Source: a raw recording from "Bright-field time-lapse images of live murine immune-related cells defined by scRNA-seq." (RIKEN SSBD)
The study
The depositors filmed single live mouse cells without labels, then isolated each one with an automated cell picker and profiled it by single-cell RNA sequencing, which gave its type. One set covers three cell lines (T cell, leukemia, hematopoietic progenitor), apparently imaged as a mixture (inferred from the file name); another covers primary blood mononuclear cells.

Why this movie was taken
It is one of many recordings pairing a cell's appearance over time with its sequencing-defined type; it was not chosen for any event. This cell was assigned to the T cell line. Greyscale bright field, Nikon Ti2-E, 20x objective, one focal plane; brightness is optical contrast and depends on focus, not a reporter. 30 frames, 1 min apart, 0 to 29 min. The field is a 32 x 32 µm crop, enlarged 4x from 100 x 100 pixels (0.08 µm per pixel as shown), so fine detail is limited. Contrast is fixed; no frames were dropped or averaged. The crop appears re-centred on the cell in each frame (inferred), so travel across the dish cannot be read. No treatment is recorded; medium, temperature and substrate are unknown.

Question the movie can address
What do the outline, size, surface and internal texture of this cell look like over 29 min, and do they change?

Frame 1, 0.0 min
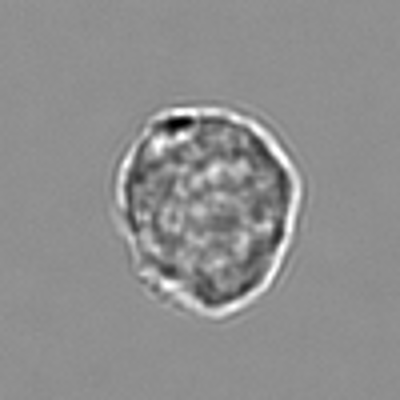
This is a single living mouse cell, assigned to a T cell line by the sequencing done after filming. T cells in general hold a large nucleus in a thin cytoplasm containing mitochondria, vesicles and granules. Beneath the plasma membrane, a contractile actin-myosin cortex sets the shape. Cortical tension rounds up an unattached cell, while local actin assembly or cortical weakening lets ruffles or blebs form. With no stimulus recorded, the movie probes the cell's spontaneous behaviour: whether its outline, surface and interior hold steady over half an hour.

At the start the cell is rounded but not relaxed into a sphere. It measures roughly 15 by 17 µm, far larger than a typical resting lymphocyte, as expected of a growing, cycling line. Its continuous, sharply refracting edge suggests an intact membrane, though bright field cannot prove viability. The outline is gently angular, and on one lower flank the margin is thinner and uneven, with small irregularities that could be ruffles, a small bleb or attached debris. There is no leading edge or uropod, so the cell is not visibly polarised for crawling. The grainy interior probably reflects organelles overlying the nucleus, whose boundary cannot be resolved. A strongly refracting body lies just inside the upper margin, perhaps a vacuole, lipid droplet or membrane fold.

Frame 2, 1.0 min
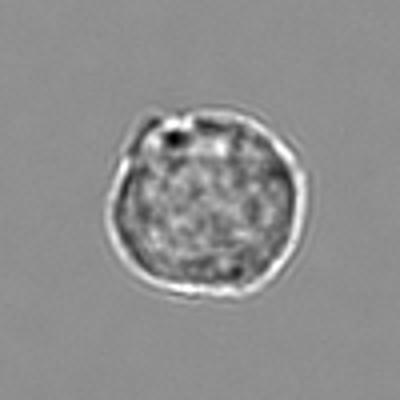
Within a minute the cell has reshaped without obviously growing or shrinking. Its longer axis has swapped, from about 15 by 17 µm to about 16 wide by 15 high, so the projected area is nearly unchanged. The angular lower end has become a smooth, broad curve, and the uneven flank is no longer visible there. Beside the refracting body, the upper margin has instead lost its crisp rim and carries a thin, faint-edged bulge, probably a shallow bleb or ruffle. One explanation is a shift in cortical tension, with one surface region smoothing while another yields.

The loose cell could equally have rolled, swinging the irregular patch to a new position and turning its long axis. The grains cannot be matched between frames, which fits rolling, organelle movement or a focus change. The dark body is now more compact and lies slightly deeper, but it may not be the same structure as before.

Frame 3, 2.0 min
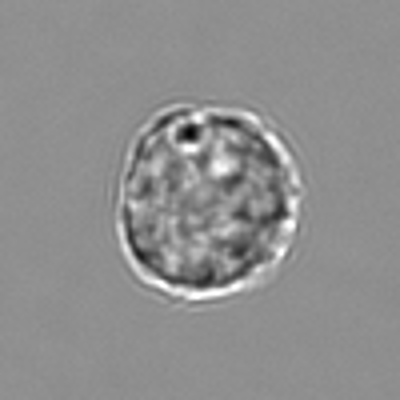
The cell keeps remodelling its surface, and the site of irregularity has moved. The shallow bulge beside the dark body has been drawn into a rounder, nearly continuous contour, as expected if a bleb or ruffle is retracted when actin and myosin reassemble beneath it. The lower flank on the opposite side, smooth a minute ago, is now uneven, with a thin, faint-edged margin and a small bump higher up. The cell has narrowed from about 16 to 15 µm and is about 15.5 µm tall, a drop of roughly 6% in projected area that could be shape or focus rather than volume loss.

The dark body remains just under the upper margin, beside the same break in the rim, so it is probably one persistent structure. Its core, nearly 2 µm across and ringed, suits a vacuole or lipid droplet better than a fold. It has slipped about 1 µm along the margin, too little for a large turn in the image plane. The interior grain, however, no longer matches that of a minute ago, so the cell could have spun about an axis near the dark body, and some of the changed flank may be other surface brought into view.

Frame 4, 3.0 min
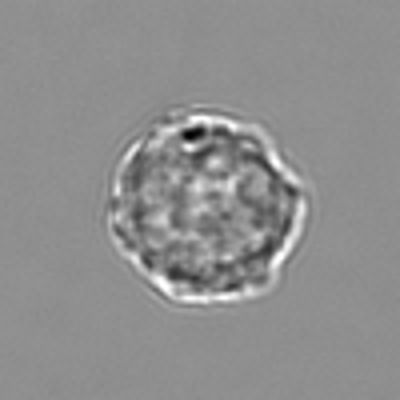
The cell's surface becomes active at several places at once, turning a nearly round outline into a scalloped one. The flank that carried a small bump now juts into a blunt shoulder, with a flattened, slightly indented margin above it. The lower flank carries a low lobe, with a dark band running behind it. The opposite side, smooth a minute ago, has bulged and become broken-edged. Probably the cortex is yielding or pushing locally while neighbouring stretches stay taut. The dark band could be old cortex left beneath a bleb, or simply the edge of denser cytoplasm. No side dominates, so this is not polarisation for crawling.

The cell has widened to about 16 µm at nearly unchanged height, so the earlier narrowing was probably shape or focus, not lasting volume loss. The dark body stays under the upper margin, so the cell has not turned far in the image plane, but with the interior grain again poorly matched, a spin about an axis near that body is not excluded. The body is now flattened along the membrane. That weakens my preference for a round vacuole or droplet and reopens a membrane fold, although tilt or focus could also change its shape.

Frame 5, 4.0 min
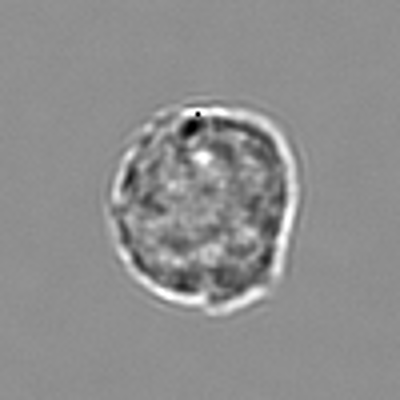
The cell takes back most of last minute's protrusions within a minute, so its surface deformations are brief and reversible. The blunt shoulder is gone and the indented margin above it has filled out, leaving one smooth, slightly flattened side. The lower part of the opposite flank has also regained a continuous edge. Probably actin and myosin have pulled the yielding stretches taut again, though a small tilt could hide a protrusion.

The lower lobe persists but has changed: it is now a shallow swelling about 5 µm wide that meets the neighbouring margin at a sharp step. Such a step fits a bleb bounded by firmly attached cortex, or a ruffle seen edge-on. The cell has narrowed slightly, to about 15.5 µm, and lengthened from about 15 to 16.5 µm, so its projected area has risen by nearly a tenth. It may have flattened along the viewing axis at constant volume, but thickness is unseen and focus could contribute.

The upper margin beside the dark body still looks double and broken. That body is compact again, so its flattening was temporary and does not favour a fold over a vacuole or droplet.

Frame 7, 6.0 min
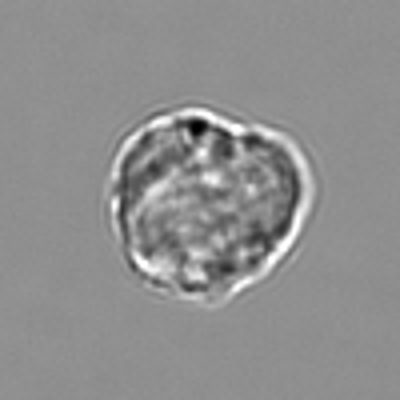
The cell is now pushing out one whole side rather than a small patch. The flank that lay flattened at 4 min has become a broad lobe, set off from the dark body's side by a notch. The notch was already faint at 5 min beside a small upper shoulder, and it deepened as the lobe filled out by 6 min. This is broader than the earlier swellings, so contraction elsewhere in the cortex probably drives cytoplasm into a weaker region, although local actin assembly could also contribute.

Meanwhile the lower lobe has narrowed to a blunt, faint-edged tip, and a thin margin lies outside a sharper inner edge beside it, like a shallow bleb or ruffle. The upper margin opposite the new lobe is continuous again. The cell is about 16 µm in both directions, so reshaping needs no volume change.

A curved inner boundary has appeared on the side opposite the lobe, possibly the nuclear edge or a surface fold; tilt or focus could have exposed it. The dark body's steady position still argues against a large roll.

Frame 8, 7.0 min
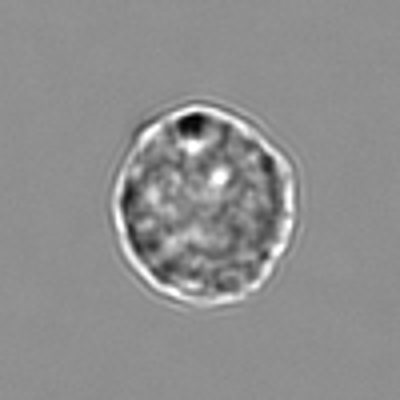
The cell has withdrawn the broad lobe within a minute, so even a protrusion spanning a whole side is brief and reversible. The notch beside it has filled out, leaving a blunt corner and a slightly uneven rim on that flank. The lower tip and thin outer margin have also gone, and the surface there is smooth. Probably actin and myosin have rebuilt and tightened the cortex beneath the weak side, returning cytoplasm to the cell body; a small tilt could hide some of the lobe.

The cell has narrowed from about 16 to 14 µm while staying about 16 µm tall. It may have thickened along the viewing axis as it rounded, so the smaller projected area need not mean volume loss.

The curved inner boundary has vanished with the lobe, which favours a temporary fold slightly, although a nuclear edge could have left focus. The dark body stays under the upper margin but looks broader, with a bright patch beneath it, as tilt or focus could produce in a droplet or vacuole.

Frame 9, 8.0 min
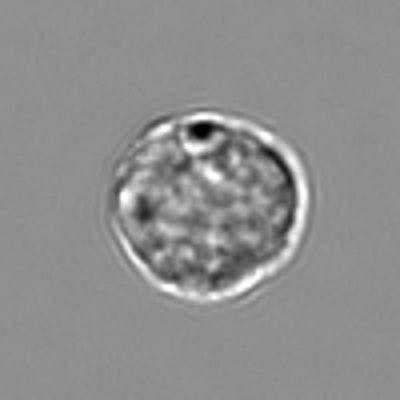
The cell rounds up again while its surface activity switches sides, so the smoothing at 7 min was not a return to rest. The flank that had made the broad lobe has lost its blunt corner and is now an even, continuous arc, probably under uniform cortical tension. The opposite flank, smooth a minute ago, now has a faint, broken margin from beside the dark body to mid-height, suggesting a shallow bleb or ruffle, though local defocus could thin the rim too. The cell has widened from about 14 to 15.5 µm and shortened from about 16 to 15 µm, keeping its projected area and so indicating reshaping.

The dark body is again compact, with a bright crescent curving around its inner side, which fits a round vacuole or droplet better than a fold. A bright granule deeper inside, probably the same one as at 7 min, also stays nearly in place. Together these landmarks argue against a large roll and favour local cortical change.

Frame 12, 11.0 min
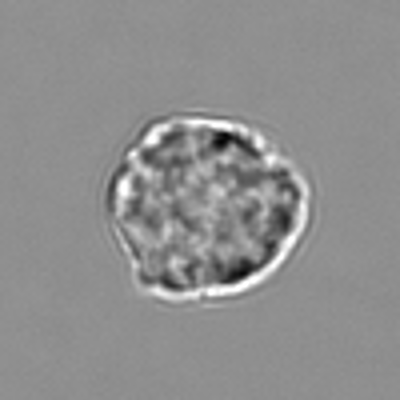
The cell shifts from rounding up to remodelling much of its surface, though one lower flank stays smooth throughout. By 9 min the flank that was faint and broken has become a row of small bumps outside a curved inner boundary. This suggests shallow blebs or ruffles around denser cytoplasm or a fold. At 10 min the broken rim spreads past the dark body and down that flank. By 11 min these small irregularities have merged or been replaced by larger ones: notches on either side of an upper cap, and a flattened lower side ending in a sharp corner. Probably contractile stretches of cortex are indenting while weaker ones yield. Overall size barely changes, so there is no sign of swelling or shrinkage.

The dark body loses its bright crescent and shrinks by 10 min; at 11 min a dark streak lies farther along the margin, not certainly the same structure. With the bright granule also lost, these landmarks no longer rule out a tilt or partial roll, and focus may contribute.

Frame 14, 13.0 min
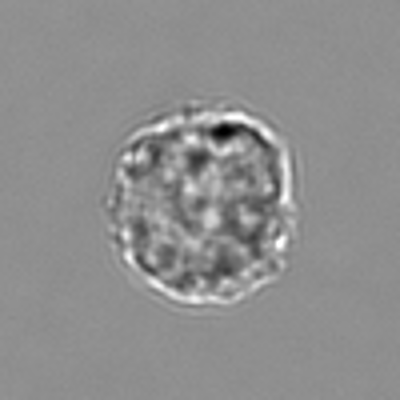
The cell relocates its surface activity again, and the lower flank that had stayed smooth through the last bout now yields. By 12 min the sharp corner and flattened side beside it have been drawn into an even arc, while the upper flank still carries a beaded rim. By 13 min that upper flank has largely smoothed. The previously quiet lower flank instead has a thin, broken margin outside granular material, starting at a sharp step from the taut rim above. This suggests a cluster of small blebs or ruffles, probably where the cortex has loosened or actin is pushing locally. Smaller bumps remain on the opposite side. No stretch of surface seems permanently stable, and there is still no crawling front.

The dark body is compact at 12 min and flatter at 13 min, with a bright inner border both times. It sits where the 11 min streak lay, so the two were probably the same structure. That means it slipped about 2 µm along the margin between 10 and 12 min, and it now lies 4 to 5 µm from its starting place, always moving the same way round. The cell may be turning slowly, or the body may be travelling beneath the cortex; the coarser interior cannot decide between them.

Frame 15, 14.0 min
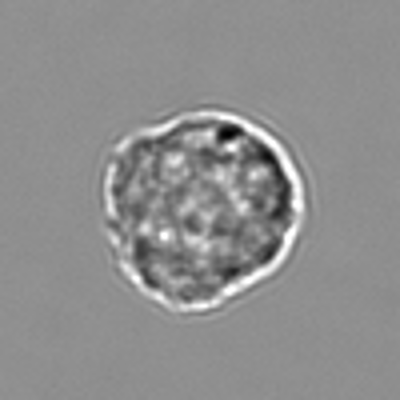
The cell clears the cluster of blebs or ruffles from its lower flank within a minute, so that once-quiet stretch yielded only briefly. A continuous, strongly refracting rim now runs there from the dark body's side, with no step and only a slight flattening below. Probably actin and myosin rebuilt a taut cortex beneath the small bulges, although they could instead have merged into one smooth outward curve, or a sharper focus could hide them.

The opposite side is still being deformed. A shallow indentation now separates the upper cap from a low, broad shoulder, and the margin below that shoulder remains thin and broken. The cell has widened from about 14.5 to 16 µm and gained about half a micrometre in height, so its projected area has risen by roughly a tenth. It had kept close to the smaller area since 7 min. Flattening along the viewing axis, swelling and a change of focus would all look like this, because thickness is unseen.

The dark body holds its place this minute, with a bright spot on its inner side, so the cell has not turned far in the image plane. The deeper grains, including a newly bright one, cannot be matched with confidence.

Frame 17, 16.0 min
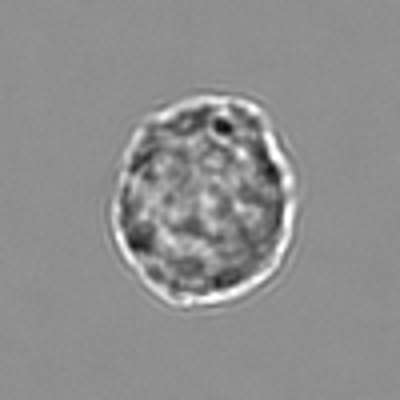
The cell first reworks one flank, then lengthens toward the dark body's end. By 15 min the dent beneath the upper cap has filled out, and the neighbouring shoulder has become a rounded lobe above a sharp notch. The lower margin has also become thin and broken. By 16 min the lobe and notch are gone, the lower margin is continuous again, and the cap protrudes between faint steps. Probably the cortex tightened around the cell's sides and pushed cytoplasm toward a more yielding cap, although local actin assembly could contribute.

The cell has narrowed from about 16 to 14.5 µm and lengthened to about 17 µm, so its projected area hardly changes and swelling is not needed. This single elongation does not establish a crawling front.

The dark body now sits clear of the rim inside a bright ring. This strengthens the case for a vacuole or droplet over a membrane fold, though tilt or focus could also separate them. The changed interior grain leaves a partial roll possible.

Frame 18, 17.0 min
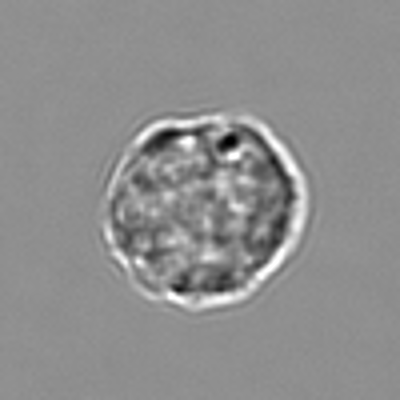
The cell pulls its protruding cap back within a minute, so the elongation at 16 min was another reversible deformation rather than the start of crawling. It has shortened from about 17 to 15.5 µm and widened from about 14.5 to 16 µm at nearly constant projected area, so cytoplasm has probably been pushed back toward the sides as the cortex over the cap tightened. The former cap is now flattened, with a shallow dip beside the dark body, while the flank on the dark body's side bows outward in a continuous arc.

The opposite lower flank has yielded instead. A thin, faint-edged swelling about 4 µm wide ends at a sharp step against the taut lower margin, as a small bleb bounded by attached cortex would, although a ruffle is possible.

The dark body stays about 2 µm beneath the surface, so the cell has not tipped far enough to carry it inward or along the rim. A spin about an axis near that body would not show this way, and the interior grain is too changed to exclude one. Its bright ring is now mainly an inner patch, so tilt or focus still affects its appearance.

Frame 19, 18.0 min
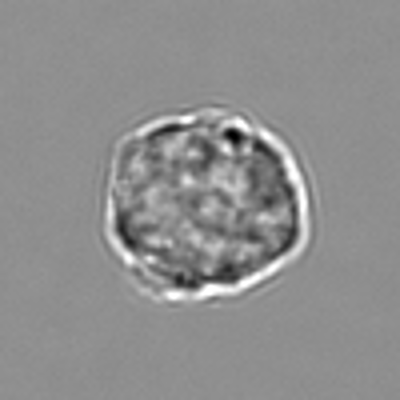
The cell keeps its size, about 16 by 15.5 µm, but redistributes its surface deformations, so the outline becomes more angular. The dip beside the dark body has filled out into a low, faint-edged cap between breaks in the rim, as a shallow bleb or ruffle would. The lower flank opposite the cap has flattened into a nearly straight side, and blunt corners have formed on both flanks. Probably stretches of cortex are tightening while the membrane near the dark body yields, although a small tilt could alter the contour too.

The swelling on the other lower flank persists as a thinner crescent, now with a clearer line beneath its faint outer margin. This fits a partly retracted bleb over old or rebuilding cortex, but a ruffle seen edge-on could look similar.

The dark body now nearly touches the rim, with two bright patches on its inner side. It has moved less than 1 µm, and much of the interior grain can be recognised from a minute ago, as has been rare in this movie. Together these argue against a large roll, so the reshaping here is more securely cortical than in most minutes.

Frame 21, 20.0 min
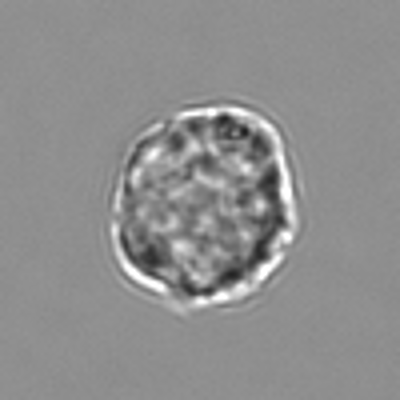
The cell moves its surface activity around the periphery again while narrowing from about 16 to 15 µm and lengthening from about 15.5 to 16.5 µm. By 19 min the cap beside the dark body has become a taut, continuous arc and the crescent on the lower flank has given way to a shallow dip. A small, faint-edged lobe appears higher on that side, probably a bleb or ruffle. By 20 min the lobe has merged into the contour and the dip has filled out. The flank on the dark body's side has straightened, with a small bump and notch below it, and a faint tip projects from the lower end. Probably the cortex keeps tightening in some stretches as others yield, without establishing a crawling front.

The dark body slips about 1 µm farther along the margin, continuing its slow drift toward one flank. It appears as two dark spots at 19 min and a cluster around a bright point at 20 min. My preference for a single vacuole or droplet is therefore weaker: several clustered vesicles or granules are possible, although focus could also alter its contrast.

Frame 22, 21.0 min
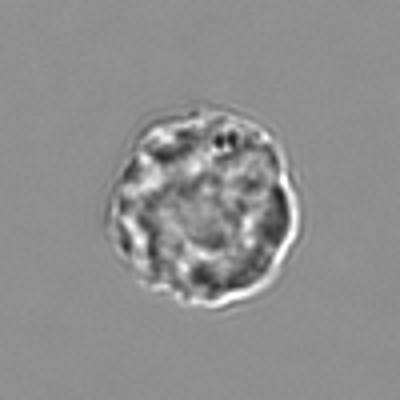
The cell smooths one flank while the opposite side breaks up into fine irregularities, so its cortex is now unevenly organised from side to side. On the dark body's side, the notch has filled out and the lower flank has become a taut, continuous arc. The opposite lower flank, taut a minute ago, is now thin and ragged. Streaks lie 1 to 2 µm inside its margin, and the faint lower tip has given way to this uneven edge. Probably small blebs or ruffles overlie that side, with the streaks marking folds or the edge of denser cytoplasm. The rim also fades across the top; uniform defocus would not spare the sharp flank. The cell measures about 15 by 16 µm and its projected area has dropped by 5 to 7%, to the smallest so far, though part of that may be the faint edge escaping view.

The dark body resolves into two spots about 1 µm apart, as at 19 min. This recurrence favours paired vesicles, granules or droplets over one large vacuole. The spots stay near their place, but the rest of the interior has changed beyond recognition within the minute, so a roll that brought ragged surface into view remains possible.

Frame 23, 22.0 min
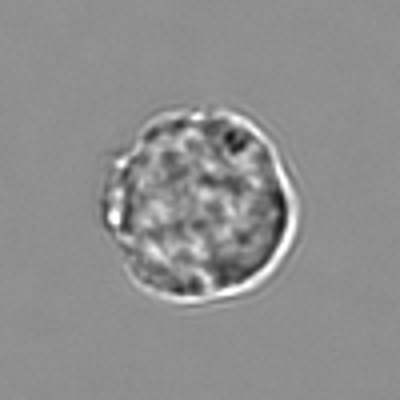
The cell gathers the scattered irregularities of its ragged side into two clearer bulges. At mid-height, a low, faint-edged swelling about 6 µm long and 1 to 2 µm deep lies between notches, with bright beads outside a dark inner line. This suggests shallow blebs or a ruffle outside older cortex or denser cytoplasm. Below it, the ragged margin has become a smooth arc, but an oblique bright line runs inside from the notch toward the lower rim. The arc may therefore be a broader bleb rather than fully tightened cortex, with the line marking its base or a fold.

The rim has sharpened across most of the top, and the opposite flank remains taut. The cell stays near 15.5 µm in both directions, so reshaping is enough.

The paired dark spots have turned obliquely and shifted by less than 1 µm, through local organelle movement or a small tilt. The finer interior grain also allows tilt or a focus change.

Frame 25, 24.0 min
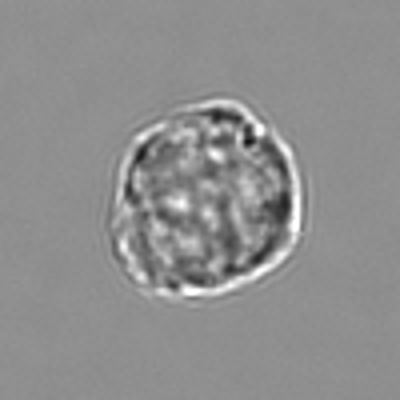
The cell loses its separate mid-height swelling by 23 min and pushes out a small, sharply bounded protrusion at the upper pole beside the dark body. The swollen flank becomes one continuous, angular edge without moving clearly inward, so the swelling may have merged into the contour rather than retracted. The polar protrusion, about 3.5 µm wide and just over 1 µm deep, lies outside a distinct line continuing the cell's rim. That is the clearest bleb-like form so far: membrane probably lifted off an older cortex, although an edge-on ruffle remains possible. By 24 min the inner line has gone and the protrusion has merged into a broader, continuous cap. In other blebbing cells the cortex left behind is degraded while a new one forms under the membrane (PMC5532237), which would explain this.

The lower flank opposite the dark body has a thin, faint margin at 23 min, then swells again with bright beads outside a dark inner line, so activity there recurs.

The body stays about 15 µm wide, needing no volume change. The dark spots merge into one, then separate again about 1 µm from their earlier place, so paired vesicles remain plausible but focus or tilt still matters.

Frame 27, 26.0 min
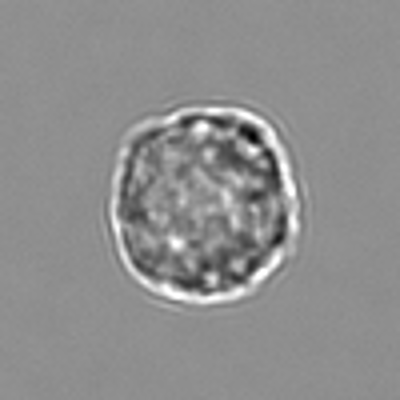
The cell switches its active surface from one lower flank to the other while its size holds near 15 by 15.5 µm. By 25 min the beaded swelling has become a taut, continuous arc, probably as actin and myosin rebuilt the cortex there. The lower flank on the dark body's side, smooth at 24 min, instead juts into a blunt corner beneath a shallow dip. A dark line runs about 3 µm inward from that corner, perhaps a surface fold or the border of a bulge partly overlying the cell.

By 26 min the corner and inner line have largely gone, leaving a thin, faint margin, so this deformation was also brief. A low, faint-edged shoulder now meets the upper rim at a step on the opposite side, like a shallow bleb or ruffle.

The dark body keeps its place, arguing against a large roll. It becomes one round form with a bright inner crescent at 25 min, then flattens along the rim, so the case for paired vesicles weakens and a single vacuole or droplet is again plausible; focus could affect either reading.

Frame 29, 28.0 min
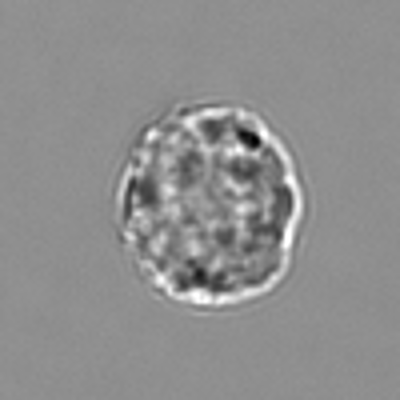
The cell first draws into an angular outline, then lets both flanks yield. By 27 min the shoulder opposite the dark body has become a long, straight side. The dark body's flank has also straightened, and a blunt, faint tip projects from the lower end, probably as tightening cortex pushed cytoplasm toward a weaker spot.

By 28 min the tip has gone. The dark body's flank now bulges at mid-height above a shallow dip, and the opposite side is beaded and broken around a thin crescent about 3.5 µm long. Both the bulge and crescent hold smooth, dark material just inside the rim, as expected of shallow blebs whose cytoplasm has not yet filled with organelles, although folds are possible. The cell is about 15 by 16 µm, with a projected area roughly a tenth smaller than at 27 min. It may have thickened along the viewing axis, or a faint part of the edge may be out of focus.

The dark body stays within about 1 µm of its place and is now compact with bright patches beneath it, which suits one vacuole or droplet. The much coarser interior cannot be matched to the minute before, so tilt, focus and organelle movement all remain possible.

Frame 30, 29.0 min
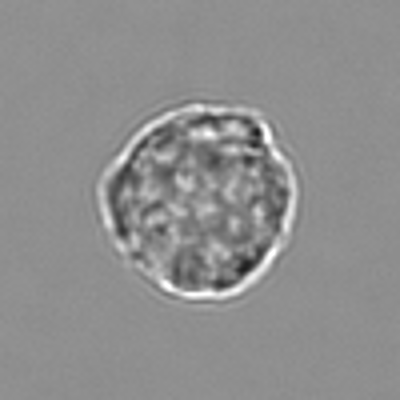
The cell ends the movie still reshaping. The thin crescent and beaded margin opposite the dark body have become a larger, blunt shoulder with a continuous edge, so that bulge probably grew or merged with its neighbours rather than retracting. The mid-height bulge and dip on the dark body's flank have evened into an arc, as a tightening cortex would do, while a small notch now sets off a cornered cap around the dark body. The lower flank beneath the shoulder stays thin and faint. The cell has widened from about 14.5 to 16 µm at nearly constant height, within its earlier range.

The dark body has broken into small spots among bright streaks, so one vacuole or droplet is again less certain; tilt or focus could explain this and the finer grain. The one cumulative change is its place: it has crept round the margin by about 60 degrees, some 7 µm, since the start.

Over 29 min the surface never settled, yet the cell showed no division, crawling front or net size change. Bleb-like cortical remodelling explains the fast changes best, but without an actin or membrane marker, ruffles and small rotations remain possible, and the creeping dark body may reflect a slow turn of the whole cell.

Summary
This T-line cell seems to be a loosely attached cell whose contractile actin-myosin cortex holds it nearly round while local stretches repeatedly yield, bulge and tighten. At 0 min one lower flank was already uneven. A broad lobe spanned one side at 6 min and was gone at 7. Cells of this kind probably bulge when cortical tension drives cytoplasm toward a weak stretch, then recover as cortex is rebuilt. The cap that lengthened the cell at 16 min was withdrawn by 17. The clearest bleb-like form, membrane outside a distinct inner line, appeared at 23 min and merged into a continuous cap by 24. At 29 min a blunt shoulder and a cornered cap were still present.

The cell stayed about 14.5 to 17 µm wide and 14.5 to 17 µm tall, without division or a lasting crawling front. Beneath the fast reshaping, the dark body crept about 60 degrees round the margin. Its small shift in any one minute excludes a large turn in the image plane, but not a slow rotation or a spin about an axis near it.

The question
Partly answered. Outline and surface are answered well: the cell is rounded, never perfectly circular, and changes contour almost every minute with lobes, notches, ragged stretches and small bulges (3, 6, 13, 21, 23 and 29 min). Most last one or two minutes. In other cells blebs expand over about 10 to 30 s and retract over 1 to 2 min (PMC4632591), so one frame a minute misses their growth. Projected area fluctuated by about 8% either side of its mean with no net trend. It stayed low from 7 to 13 min and about a tenth higher from 14 to 19. Thickness, and so volume, is unseen.

The interior is granular throughout, but its pattern is mostly unrecognisable after a minute, with exceptions at 4 to 6, 14 to 15 and 17 to 19 min. Tilt, focus and organelle movement cannot be separated in one plane. The nucleus is not securely resolved. Bright field cannot identify the dark body or show whether actin drives the bulges.

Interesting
1. The dark body drifts one way along the upper margin, by about 5 µm between 0 and 14 min and 7 µm by 29, with a step of about 2 µm at 10 to 12 min. A similar body in another T-line cell of the set moves nearly 90 degrees round its rim. The cell may be turning slowly, or an organelle may be moving beneath the cortex. I am fairly sure of the drift, not its cause. Surface beads, a nuclear dye and lipid-droplet or lysosome dyes, imaged in 3D, would separate these.

2. The side away from the one the dark body drifts toward has the fainter rim at mid-height in every frame, and its lower flank is the fainter of the two in about 20 of 30. Two other T-line cells do not show this, so a fixed lighting fault is unlikely. It could mark weaker cortex, uneven adhesion or a tilt of this cell. Confidence is moderate for the asymmetry, low for the cause. F-actin, myosin and ezrin reporters, with the dish rotated, would test it.

3. Protrusions turn over within minutes without net size change. The outline shifts by about 0.4 µm a minute, against 0.2 µm in two calmer T-line cells and about 0.3 µm in a third. The interior pattern is also lost faster here and in that third cell. So this cell is at the active end of a small sample, and normal cortical activity, rolling and mild stress all remain possible. Filming every few seconds with membrane and actin markers, a viability dye, and myosin or Arp2/3 inhibitors would distinguish blebs from ruffles and check health.

